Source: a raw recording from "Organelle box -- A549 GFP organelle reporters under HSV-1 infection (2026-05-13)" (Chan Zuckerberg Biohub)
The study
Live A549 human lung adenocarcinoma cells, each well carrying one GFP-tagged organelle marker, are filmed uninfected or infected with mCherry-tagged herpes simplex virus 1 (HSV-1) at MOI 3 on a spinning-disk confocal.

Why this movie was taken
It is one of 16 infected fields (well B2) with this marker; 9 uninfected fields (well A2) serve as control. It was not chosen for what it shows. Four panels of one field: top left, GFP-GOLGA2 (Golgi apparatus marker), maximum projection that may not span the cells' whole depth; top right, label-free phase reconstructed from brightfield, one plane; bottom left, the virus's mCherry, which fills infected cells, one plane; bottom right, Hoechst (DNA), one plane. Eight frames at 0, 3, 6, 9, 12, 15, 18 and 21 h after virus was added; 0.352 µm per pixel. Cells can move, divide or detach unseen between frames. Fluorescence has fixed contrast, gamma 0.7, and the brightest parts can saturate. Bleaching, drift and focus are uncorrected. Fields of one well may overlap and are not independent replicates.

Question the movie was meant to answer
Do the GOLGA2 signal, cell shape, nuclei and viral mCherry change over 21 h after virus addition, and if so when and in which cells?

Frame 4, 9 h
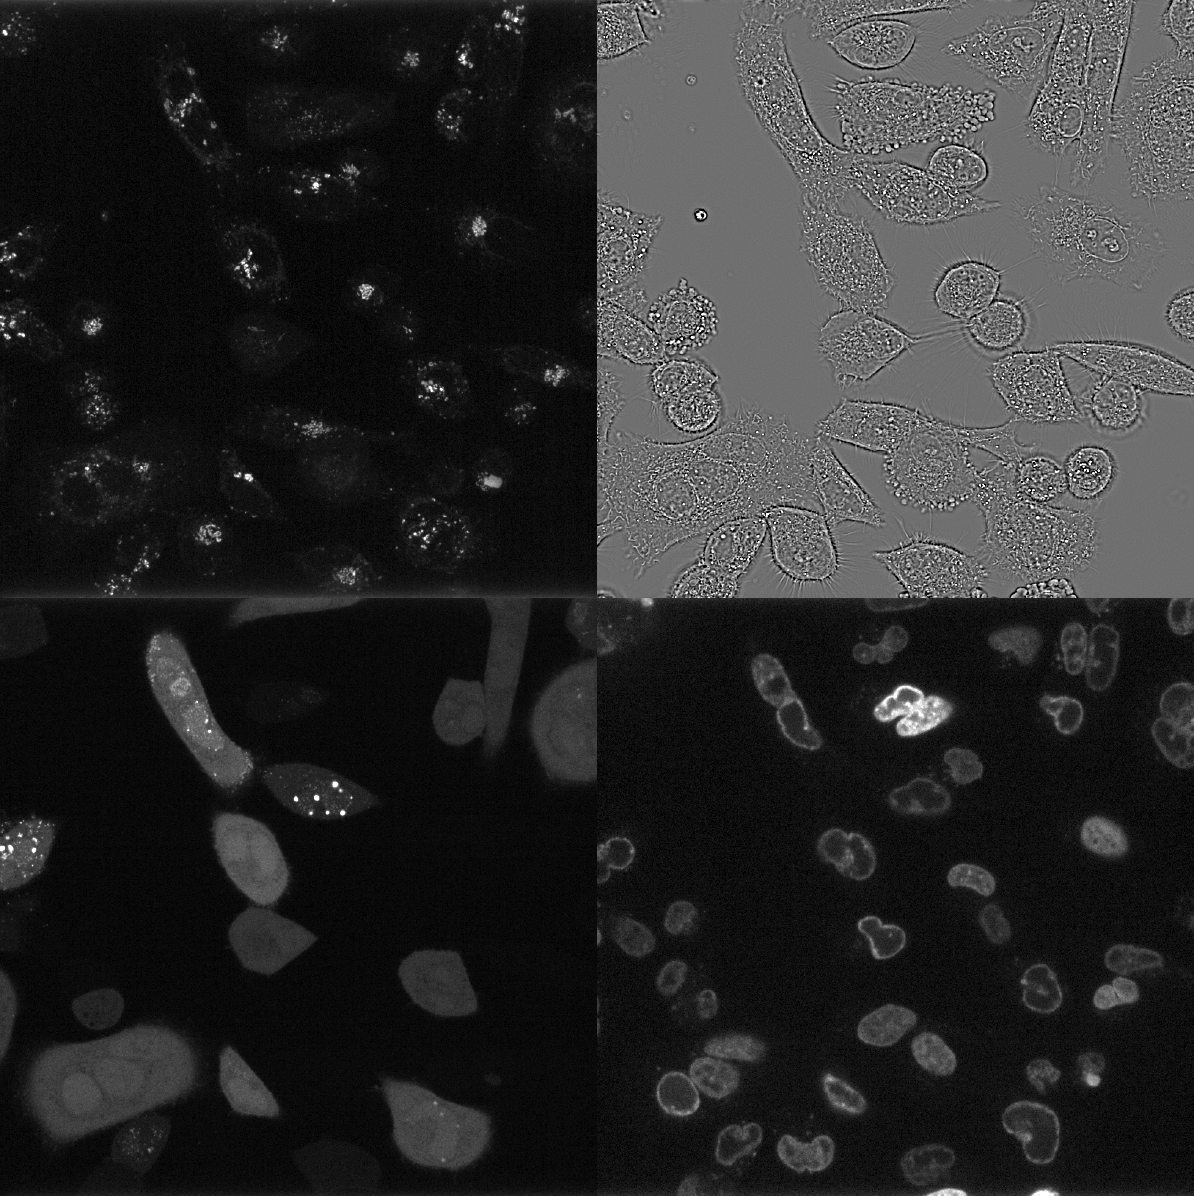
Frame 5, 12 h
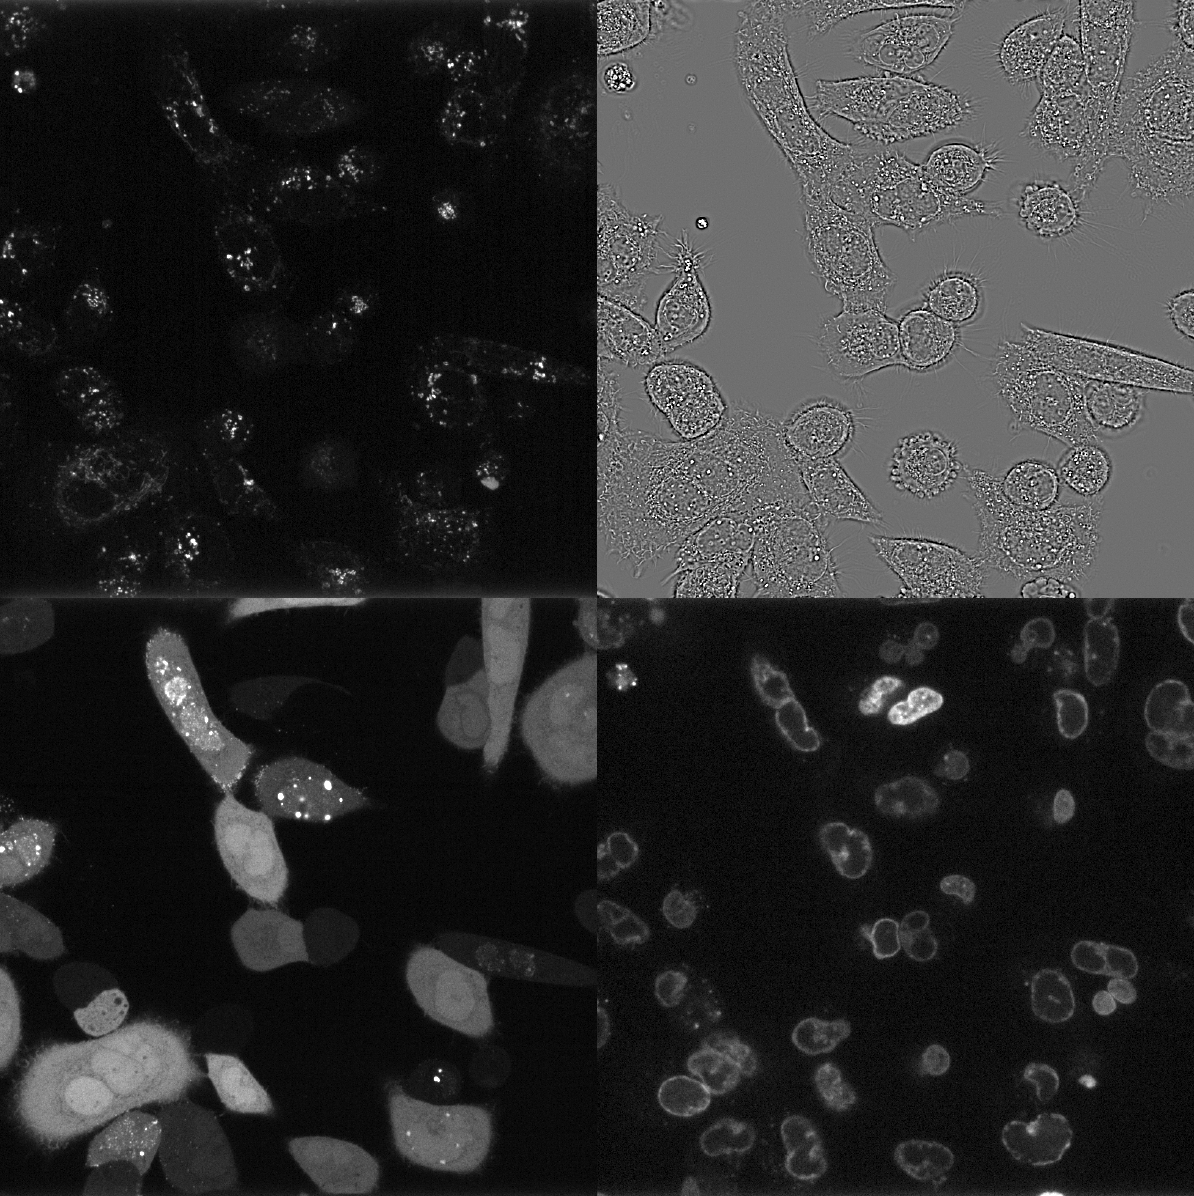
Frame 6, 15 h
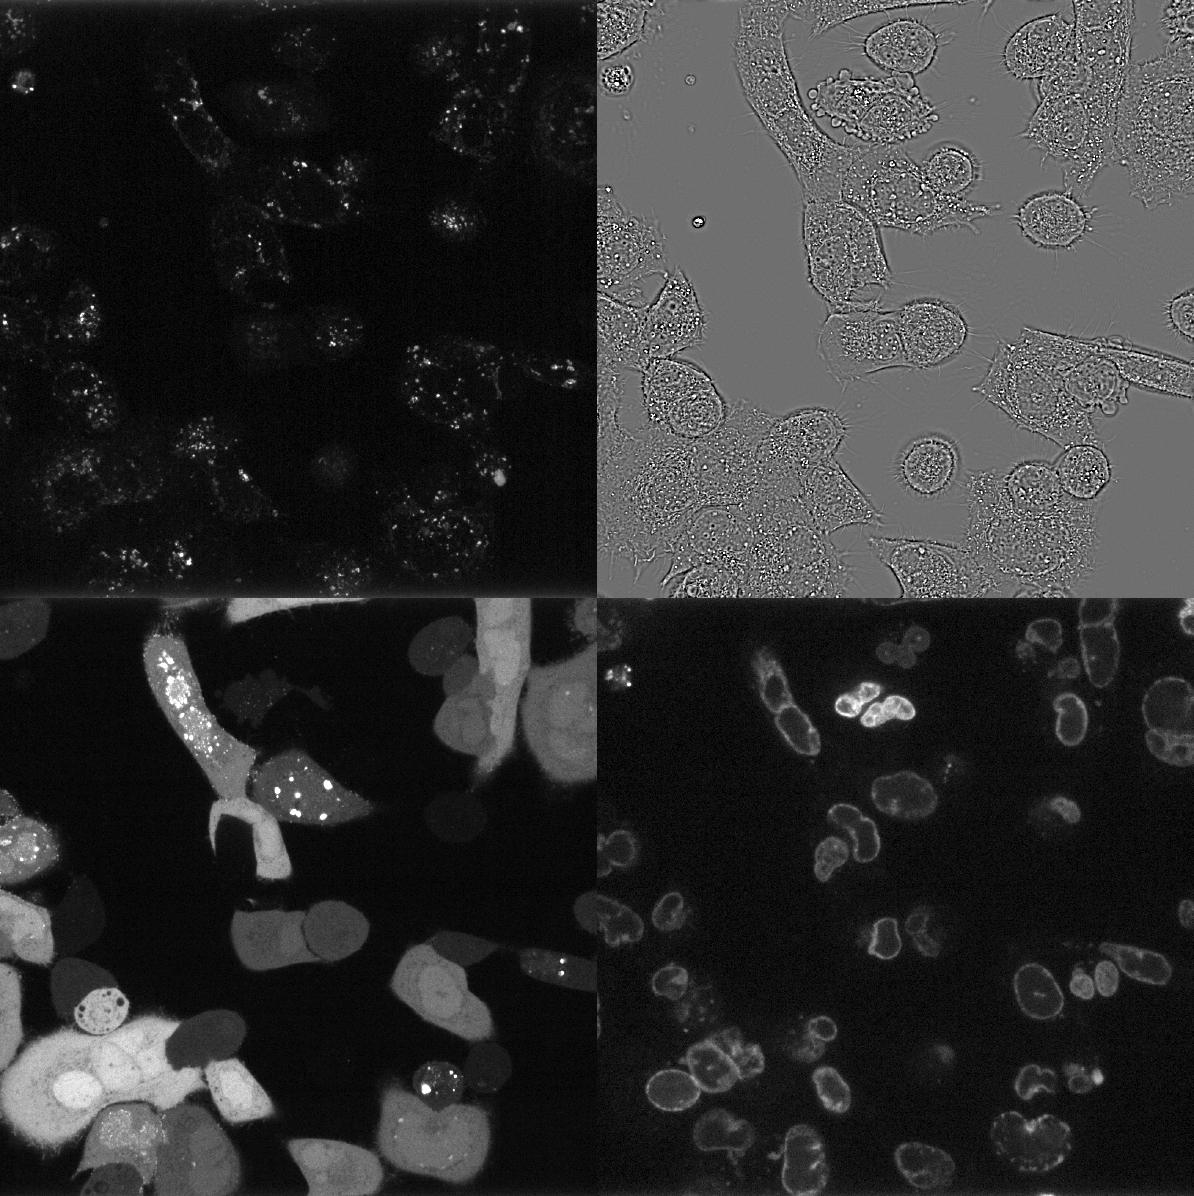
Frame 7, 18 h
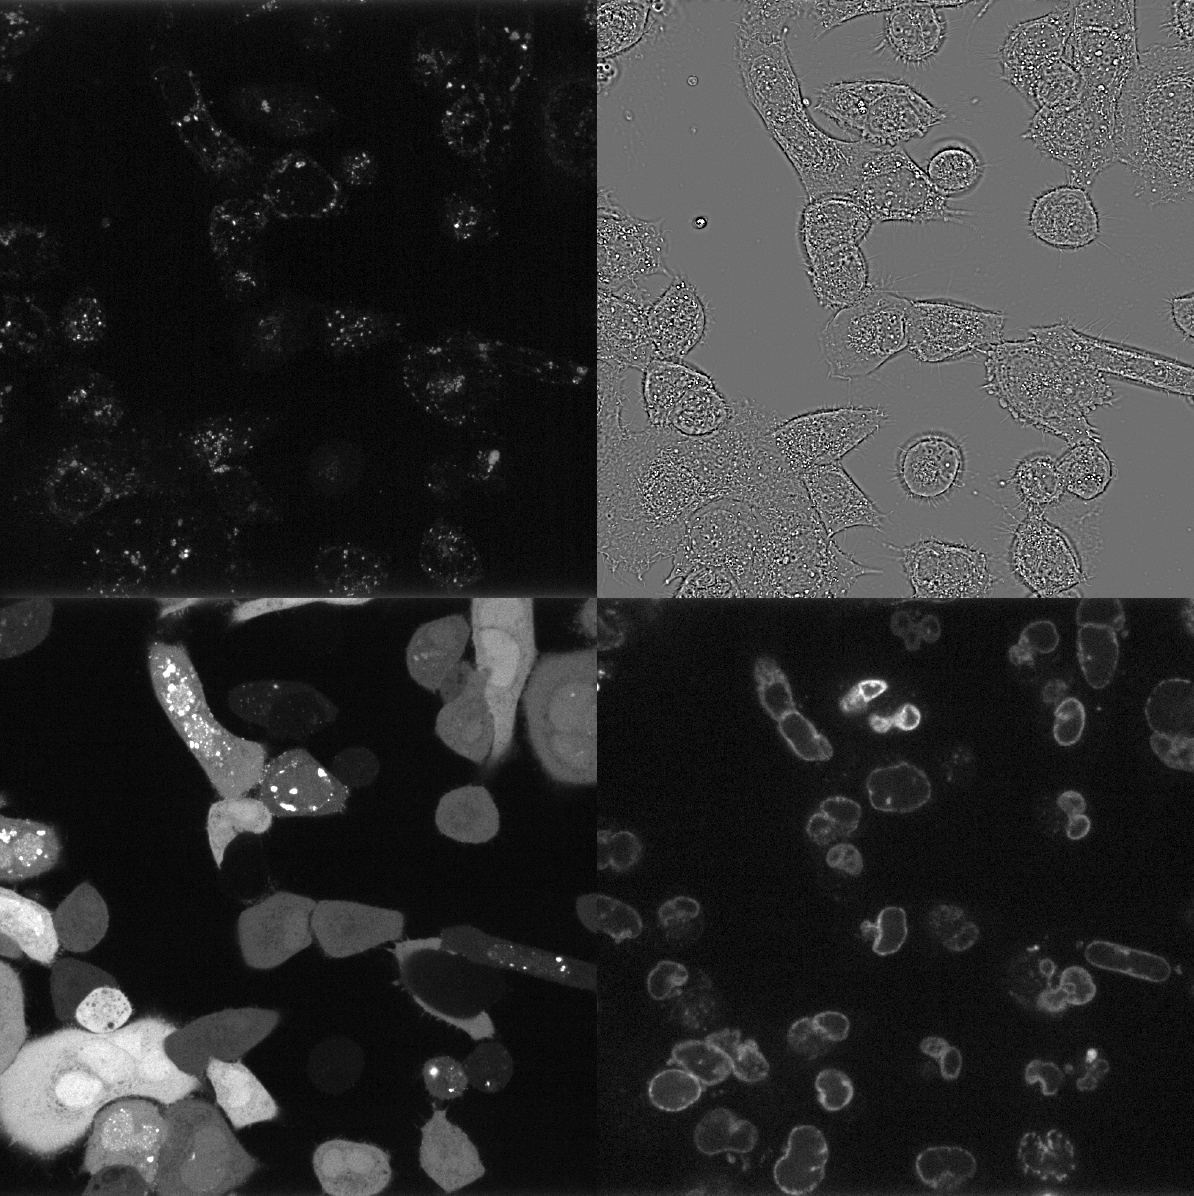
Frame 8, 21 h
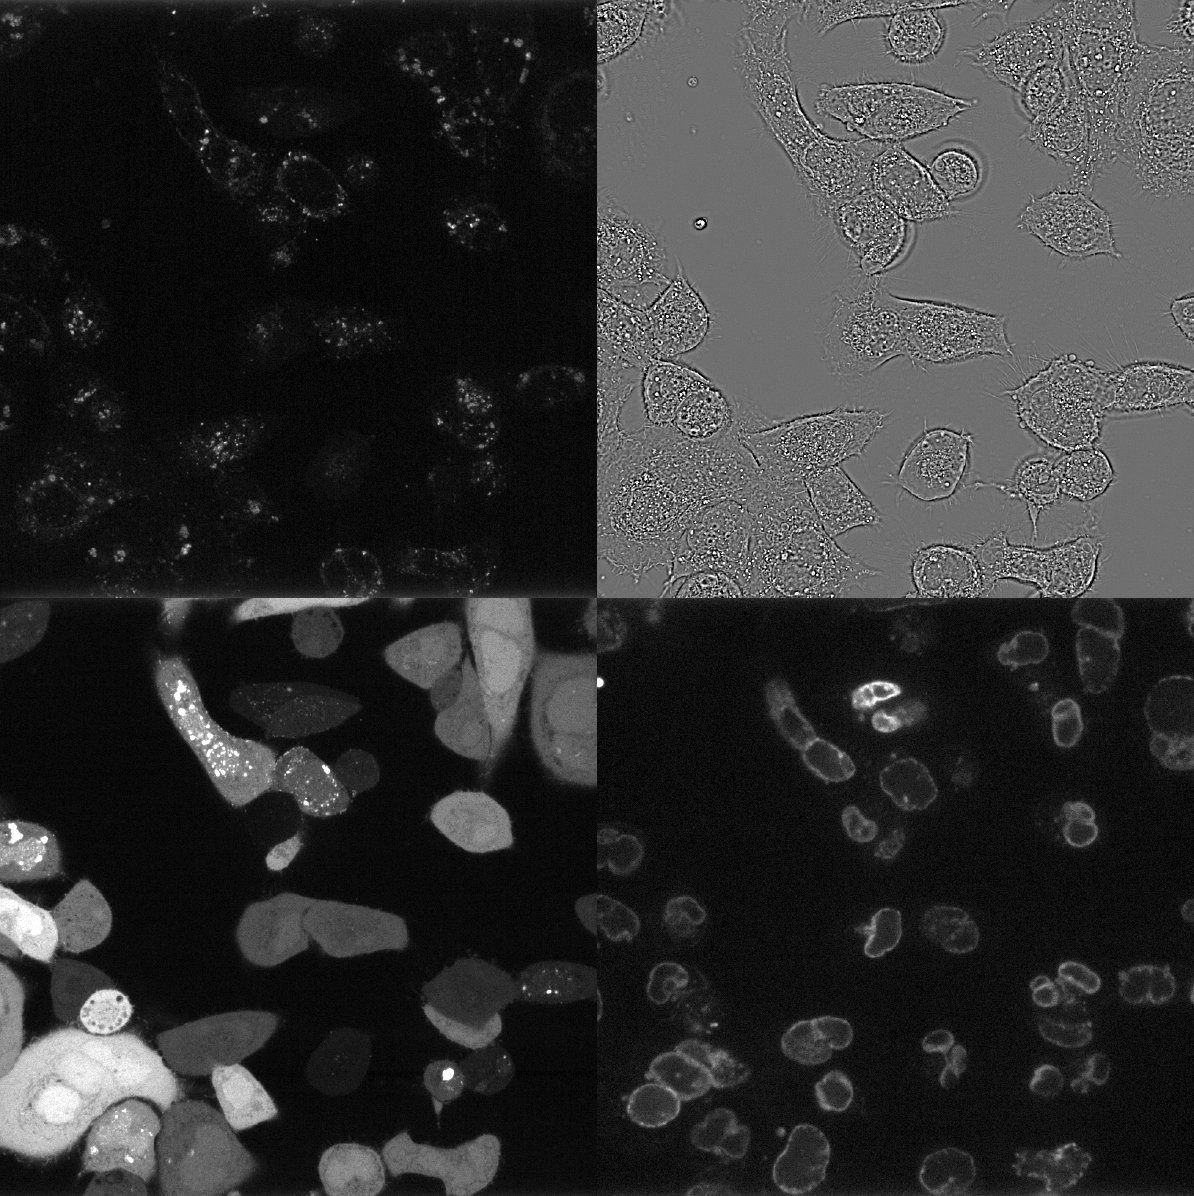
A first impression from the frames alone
Early-infected cells are reduced to shrinking crescents by darker neighbours, twice in one field. Seen: at 12 h the first cell is a filled oval with a bright nucleus. At 15 h it is a horseshoe around a dark body, at 18 h a curled strip with a bright knob, and at 21 h a small remnant, by eye a fifth or less of its former area in this plane. The second cell is filled at 15 h, a thin spiky crescent around a dark cell at 18 h, and a smaller crescent at 21 h. Borders stay sharp. The notes read each case as local displacement, but the recurrence and the continued shrinkage suggest a shared process. Inference: softened, weakly attached infected cells may be undercut or squeezed out by late-infected neighbours, or may themselves be engulfing them, as in entosis. A simple change of imaging plane is also possible.

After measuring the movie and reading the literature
Round neighbours overlap two infected cells
In 2 of 2 cases a separate neighbouring cell takes up the space of a herpes-infected cell in the single imaged slice, leaving a crescent; in 1 of the 2 a large nucleus is seen again three hours later, so at least that cell was probably hidden or pushed aside, while real loss of the other cell cannot be excluded.

Whether the two infected cells lose volume cannot be tested here: mCherry and Hoechst are single slices, frames are 3 h apart, and uninfected cells carry no fill. Those tests come first and are missing.

What is seen: in 2 of 2 named cases an mCherry-filled cell becomes a crescent beside a darker body that has its own nucleus. Display, saturation and drift do not explain this. A single section could, however, have produced the apparent shrinkage, because a cell tilted or pushed above or below the plane looks smaller.

Cell 1 goes 622, 391, 289, 94 µm² from 12 to 21 h. Its mean mCherry stays near its earlier level, while the in-plane total drops about sevenfold. A round mCherry-negative cell nearby disappears when the intruder appears (identity inferred). Cell 1's nucleus bends, folds, and ends as a small faint profile. Measurements against a purely optical reading are that the fall never reverses and that projected Golgi signal in the pair's footprint also falls (174k to 97k), though Golgi signal fades across the field. Death or partial loss of cell 1 therefore stays open, about 30%.

Cell 2 is 684 µm² at 15 h. At 18 h a neighbour, round beside it since 9 h, covers it; only a rim remains and no large nucleus is in focus. At 21 h a large bent nucleus lies in a crescent of about 205-218 µm². The lower strip alone was 122 µm² at 18 h, so shrinkage from 18 to 21 h is not confirmed; it still ends at about 30% of its 15 h area. The returning nucleus, 1 of 2 cases, is the best evidence for displacement rather than consumption. The intruder then gains mCherry (12, 18, 41), so it is late-infected; intruder 1 is not clearly so.

In 3 of 3 other infected fields of the same well I saw a crescent or indented bright cell by eye; 0 of 3 ended as a remnant, though the B_2_1 cell lost 38% of its area in plane. General retraction is not a sufficient cause: covered area clearly fell in 1 of 4 infected fields, was unchanged overall in three, and rose in the one control measured. Entosis is unlikely in the main pairs (0.32-0.61 of rays meet bright cell), but B_2_1 and B_2_0 reach 0.85 and 0.74, and one plane cannot rule it out.

Nearest opened work is neighbour-driven squeezing of Listeria-infected cells (PMC9257086). Here overlap and displacement are the best reading; force, cause and which cell lies on top are untested.

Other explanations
1. Entosis, bright cell as host. FOR: bent host nucleus is a textbook feature (PMC10907354); rays from the dark body meeting bright signal reach 0.85 in B_2_1 and 0.74 in B_2_0. AGAINST: 0.32-0.61 in the main pairs, no closed ring (the 0.61 may include the neighbour above); dark body of pair 1 changes side; no vacuole seen. One slice cannot exclude it. About 8%.
2. Engulfment of the bright cell by the dark one. AGAINST: no bright body enclosed in a dark rim; cell 2's nucleus lies at the edge. Untested in depth. About 4%.
3. Active squeezing-out of softened infected cells. FOR: HSV-1 softens nuclei (PMC12818678); nuclei bend 2 of 2. AGAINST: no extrusion, force or stiffness seen; 0 of 3 other fields end in a remnant. May act together with overlap; about 15%.
4. Death, fragmentation or shedding of cell 1 by 21 h. FOR: 94 µm² profile, small faint nucleus, lower projected GFP. AGAINST: sharp border, mCherry not diluted, no debris noted. About 30% for cell 1.
5. Focus change alone. AGAINST: a new nucleus at the site, bent nuclei, and Hoechst sharpness steady over 12-21 h (10.1, 11.0, 10.4, 9.9). About 5%.
6. Display, saturation or drift: not supported by checks.

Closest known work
Nearest opened: PMC9257086 (passages read): neighbours squeeze and extrude softer Listeria-infected MDCK cells. Same: infected cells deformed by neighbours. Differs: bacterium, collective mounds, confluent sheet, extrusion shown. Left as new: only two single-cell crescents in HSV-1-infected A549, without proof of squeezing.
PMC8979454 (passages read): HPV16 E6 keratinocytes undermine normal ones; same undercutting, opposite winner.
PMC12818678 (passages read): HSV-1 softens nuclei in Vero; may explain bending, no neighbour effect in the passages read.
PMC5215335 (passages read): pUL7-pUL51 stabilises focal adhesions, mutants round faster; explains rounding, not overlap.
PMC6249643 (passages read): cell shrinkage and detachment as known cytopathic effects; volume cycles in vaccinia.
PMC10907354 (passages read): entosis review; crescent outer nucleus, but enclosure required.
PMC10066035 (abstract only): EV-A71-infected cells extruded from organoids.

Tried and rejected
First segmentation of cell 1 at 9-18 h merged it with neighbours (800 px, discarded; redone in boxes). Nuclear areas for cell 1 at 21 h and cell 2 at 15 h picked the wrong object or a partial outline and are not used. Cell 2's full 18 h rim could not be separated from the elongated cell. B_2_1 areas at 18-21 h first lost half the ring, re-summed in a check. B_2_0 areas leaked into the neighbour. Out-of-focus mCherry in the dark cell (grey 12 to 19) was uninformative. General retraction as the cause was dropped: clear net loss of covered area in 1 of 4 infected fields only. Not run: contact counts over all 16 infected fields (4 opened); any crescent test in controls. Literature searches for HSV entosis or neighbour displacement gave no direct match.

